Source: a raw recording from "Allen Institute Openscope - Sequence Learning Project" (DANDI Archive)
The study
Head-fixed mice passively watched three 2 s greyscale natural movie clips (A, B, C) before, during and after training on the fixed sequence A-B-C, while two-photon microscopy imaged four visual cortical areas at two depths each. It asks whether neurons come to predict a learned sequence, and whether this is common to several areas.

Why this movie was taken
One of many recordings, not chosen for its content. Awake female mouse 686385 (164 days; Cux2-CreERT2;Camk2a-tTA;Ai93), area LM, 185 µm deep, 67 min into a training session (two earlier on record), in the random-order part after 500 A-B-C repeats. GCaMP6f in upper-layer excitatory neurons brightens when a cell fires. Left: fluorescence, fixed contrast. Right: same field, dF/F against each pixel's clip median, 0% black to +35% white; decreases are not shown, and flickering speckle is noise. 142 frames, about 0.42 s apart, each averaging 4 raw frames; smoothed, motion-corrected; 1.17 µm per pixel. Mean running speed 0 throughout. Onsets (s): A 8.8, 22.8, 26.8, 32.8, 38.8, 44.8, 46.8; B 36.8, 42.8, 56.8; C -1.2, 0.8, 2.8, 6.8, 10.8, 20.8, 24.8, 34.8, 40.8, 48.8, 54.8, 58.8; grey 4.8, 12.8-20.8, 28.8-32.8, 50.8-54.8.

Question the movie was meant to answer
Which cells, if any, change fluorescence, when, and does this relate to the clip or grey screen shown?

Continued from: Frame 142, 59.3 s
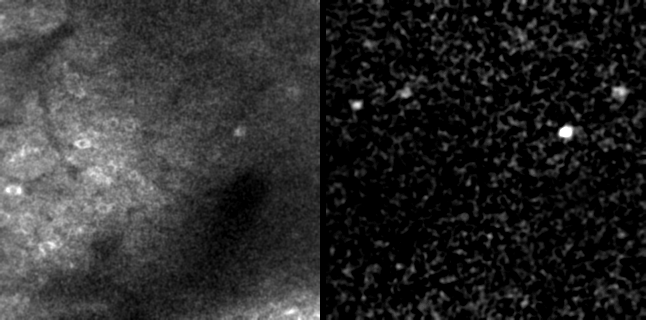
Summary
Layer 2/3 excitatory neurons in area LM receive visual input, largely from V1, but fire sparsely. Spiking admits calcium, and GCaMP6f reports each burst as a brief soma-sized rise. Over the minute, scattered neurons took turns, usually for one or two frames, while most somata stayed near baseline. Single cells also fired in grey (16.0, 31.1, 54.2 s), so activity does not require a clip.

Two dim-tissue neurons stand out. The edge cell and the central cell rose early in all eleven C clips whose onset is shown, typically peaking 0.3-0.7 s after onset and fading by about 1-1.3 s. Others joined in some repeats, notably the small soma beside the thin vessel, the field-margin cell and one low ringed-pair soma. A brief rise across the whole field accompanied the response at 21.4 s; it fits shared neuropil input, though a global change in signal cannot be excluded.

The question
Yes, for C. The edge cell fired clearly in ten C clips and weakly in one (49.2 s), and not clearly in any A, B or grey period. The central cell fired in all eleven, and otherwise only in grey just after C. No comparable shift of the stimulus times reproduces this match. C followed C, grey, A or B, and the pair responded each time, so they follow the clip's early content more than its place in A-B-C. Two earlier recordings of this mouse show a pair in matching positions doing the same, one made before any A-B-C training (eight of eight full C clips) and one in the first training session (less reliably). The preference therefore probably predates training. A and B recruited no clearly repeated group, and B played only three times. Prediction of the learned order cannot be judged, since only the C at 58.8 s followed B.

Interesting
1. The central cell also fired 0.2-0.5 s after each of the three C-to-grey switches (5.0, 13.0, 51.3 s), but not clearly when C was followed by A or B, nor at the one A-to-grey switch. It may respond to the change from C's last frames to grey, or to a missing clip. Confidence is moderate: three cases here, and in the earlier recordings it also fired at other times. Ending C early or on screens of different luminance would test this.

2. The pair keeps its timing but varies independently in strength: the edge cell nearly fails at 49.2 s while the central cell saturates, and the reverse imbalance occurs at 7.1 s. In mouse V1, movie responses are likewise stable in time but unstable in gain across weeks [PMC8397750]. Separate inputs, or eye position acting on different receptive fields, could explain it. Confidence is fairly high in the independence, low in the cause. Relating single-trial amplitudes to pupil and gaze would help.

3. A ringed soma at the edge of the lit tissue fired only just after some C clips ended (0.8, 2.9, 50.9, 57.2 s), and one low ringed-pair soma stayed bright later in C than the pair (42.0, 55.9 s). C cells may cover successive moments of the clip. Confidence is low, because clipped dF/F hides peaks and these cells skip many repeats. Unclipped traces and spike inference, with C's frames played in shuffled order, would test it.

